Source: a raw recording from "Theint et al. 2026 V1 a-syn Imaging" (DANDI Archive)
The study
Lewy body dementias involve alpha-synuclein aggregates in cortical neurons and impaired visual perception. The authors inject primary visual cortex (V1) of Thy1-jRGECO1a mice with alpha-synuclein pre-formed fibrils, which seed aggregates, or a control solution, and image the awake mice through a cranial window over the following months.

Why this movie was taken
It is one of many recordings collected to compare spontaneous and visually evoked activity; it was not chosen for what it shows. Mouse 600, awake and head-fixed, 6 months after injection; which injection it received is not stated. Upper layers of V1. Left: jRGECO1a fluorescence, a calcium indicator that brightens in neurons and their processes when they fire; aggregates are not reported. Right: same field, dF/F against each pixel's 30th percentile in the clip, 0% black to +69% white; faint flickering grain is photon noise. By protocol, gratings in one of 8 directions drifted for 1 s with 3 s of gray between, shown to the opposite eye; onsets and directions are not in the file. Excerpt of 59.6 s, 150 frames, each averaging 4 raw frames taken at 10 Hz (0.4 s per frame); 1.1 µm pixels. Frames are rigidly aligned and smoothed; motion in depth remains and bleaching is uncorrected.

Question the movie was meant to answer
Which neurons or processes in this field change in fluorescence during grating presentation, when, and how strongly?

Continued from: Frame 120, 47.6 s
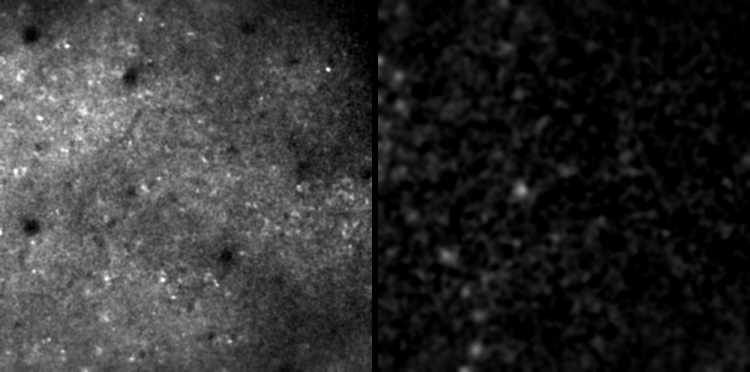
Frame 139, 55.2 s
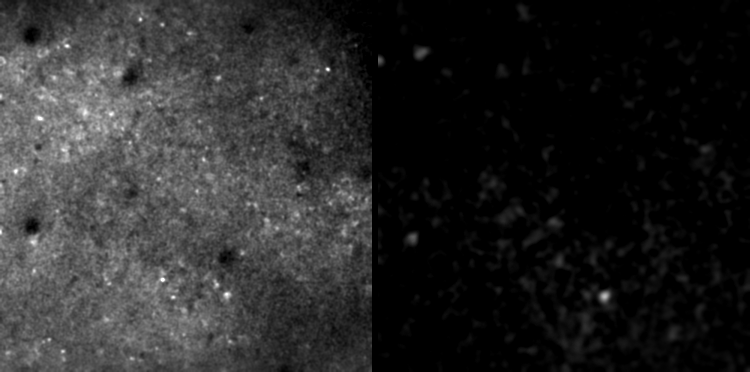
The network falls quiet, then recruits a large scattered group that turns over cell by cell. The central soma has cleared by 48.8 s, when the ring-shaped soma in the brightest neuropil is moderately active, its dark centre visible; it is near baseline by 50.0 s, as after a short burst. Two other somata, one high and one low in the field, burst at 50.4 s. Neuropil rises at 51.6 s and then collapses at 52.4 s, by about 13% across the whole field, while steady puncta stay constant. Loss of light or of focus should have dimmed the puncta too, so a pause in neuropil input is the likelier cause.

At 53.2 s a dozen or more profiles light up together, four of them strongly, probably through shared input. Membership then changes: by 54.0 s about eight profiles are raised, mostly different ones, and from 54.4 to 54.8 s the vessel-side soma is brightest. The ring-shaped soma joins only modestly. By 55.2 s this group has largely cleared and a compact profile below the lower vessel is bright.

The lows at 44.4, 48.4 and 52.4 s are 4.0 s apart, as the grating cycle predicts, so timing of the whole network to the stimulus looks likely even though individual cells vary from cycle to cycle.

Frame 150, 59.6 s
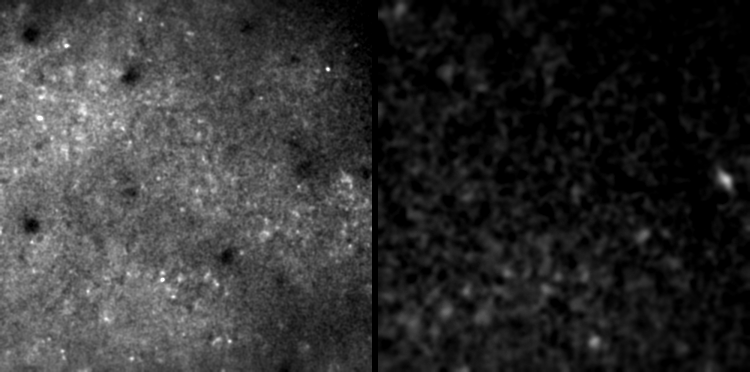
Neurons fire in a relay of brief bursts, and one then sustains a longer response. The profile below the lower vessel has mostly faded by 56.0 s, when an upper-central soma is intense even in raw fluorescence. That soma is silent by 56.8 s, as another in the brightest neuropil peaks with several weaker, scattered cells. Each far exceeds its surroundings and clears within 0.8 s, fitting short spike trains.

A low-lying soma, also active at 50.4 s, follows a different course: faint at 56.8 s, it is a bright ring at 58.0 s, dips at 58.4 s and is bright again at 58.8 s before dimming by 59.6 s. Clearance is fast, so it probably fires two spike trains in succession. At 59.6 s the elongated profile beside the speckled neuropil switches on again. Its earlier bursts at 3.6, 11.2, 23.2, 28.0 and 43.6 s all lie near the same point of a 4 s cycle, so it is probably visually driven.

Neuropil peaks at 55.6 s, 4.0 s after the 51.6 s peak, and by 59.6 s it is rising again in the lower field. The 58.0 s response falls outside this timing and could be spontaneous. Steady puncta show no matching cycle, so depth drift alone is a weak explanation for the rhythm.

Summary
Thy1-jRGECO1a reports spiking mainly in pyramidal neurons of V1: spikes admit calcium, and cells clear it within about a second. Activity over this minute is sparse, with brief bursts in a few cells separated by near-silence (deepest at 16.4, 24.8 to 25.2, 40.0 to 41.2 and 52.4 s). Scattered groups fire at 6.0 to 7.2, 13.6, 26.8 to 27.6, 38.4 and 53.2 to 54.0 s, then break up cell by cell. Several neurons recur. The ring-shaped neuron in the brightest neuropil fires at 4.4 to 5.6, 8.4 to 8.8, 10.4 to 11.2 and 17.2 s, in bouts from 20.0 to 28.4 s, at 32.8 and 36.4 s, and weakly at 48.8 s. The vessel-side soma fires at 6.4, 14.0, 18.4, 38.4 and 54.8 s, the cell near the speckled neuropil from 3.6 to 27.2 s, and a lower-field soma at 12.0, 24.0, 27.6, 31.6 and 39.6 s. Underneath, the whole neuropil rises and dips on a 4.0 s cycle. The plane shifts abruptly at 2.8 s and probably again near 37 to 39.6 s.

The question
Partly. Onsets are not in the file, but the timing is visible. Folded at 4.0 s, neuropil averages about 5% above its local mean just before a dip to about 6% below, 0.8 s later; folding at 2.8 to 5.2 s otherwise shows nothing. About a fifth of bright sites share the 4 s timing, against none to two at other periods. Other grating recordings show the field cycle, while two black-screen recordings show no clear one. Visual drive, directly or through grating-evoked arousal, is therefore likely. The clearest locked cells are the lower-field soma (bursts up to about 65% above baseline) and the elongated profile beside the speckled neuropil (up to about 75%). The vessel-side soma and the cell near the speckled neuropil reach about 90% but lock less tightly; the ring-shaped neuron is not significantly locked and its peaks exceed the display range. In V1, neuropil responds to gratings more reliably than neighbouring somata (PMC5519560), as here. Which part of the cycle held the grating, direction tuning and any effect of aggregates remain undetermined.

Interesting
1. The ring-shaped neuron fires in repeated bouts from 4.4 to 36.8 s while most cells stay quiet. Arousal, several effective directions or unusual excitability could explain this. I am confident that it fires repeatedly, but not why. Its dark centre fills at peak activity, but the indicator carries a nuclear export signal (PMC6181368), so light from surrounding cytoplasm and a saturated display are likelier than nuclear calcium. Stimulus logs and comparison of both injection groups, with aggregates stained afterwards, would test the cause.

2. The vessel-side soma, its neighbour below and a lower-field soma fire together at 6.4 to 6.8 s and again at 13.6 s, and the vessel-side soma and its neighbour partly rejoin at 18.4 s. A repeated direction or local connections could recruit them. Confidence in the recurrence is high and in the cause low; aligning it to the stimulus sequence would decide.

3. At 16.4 and 52.4 s neuropil falls by 10 to 13% while steady puncta, probably inert indicator in lysosomes, stay within about 3%. Light absorbed by blood would dim both, so a pause in neuropil calcium is moderately likely. Small stimulus-locked depth movement remains possible, though no lateral movement follows the cycle. Eye, pupil and running records, with a calcium-insensitive marker, would separate these.

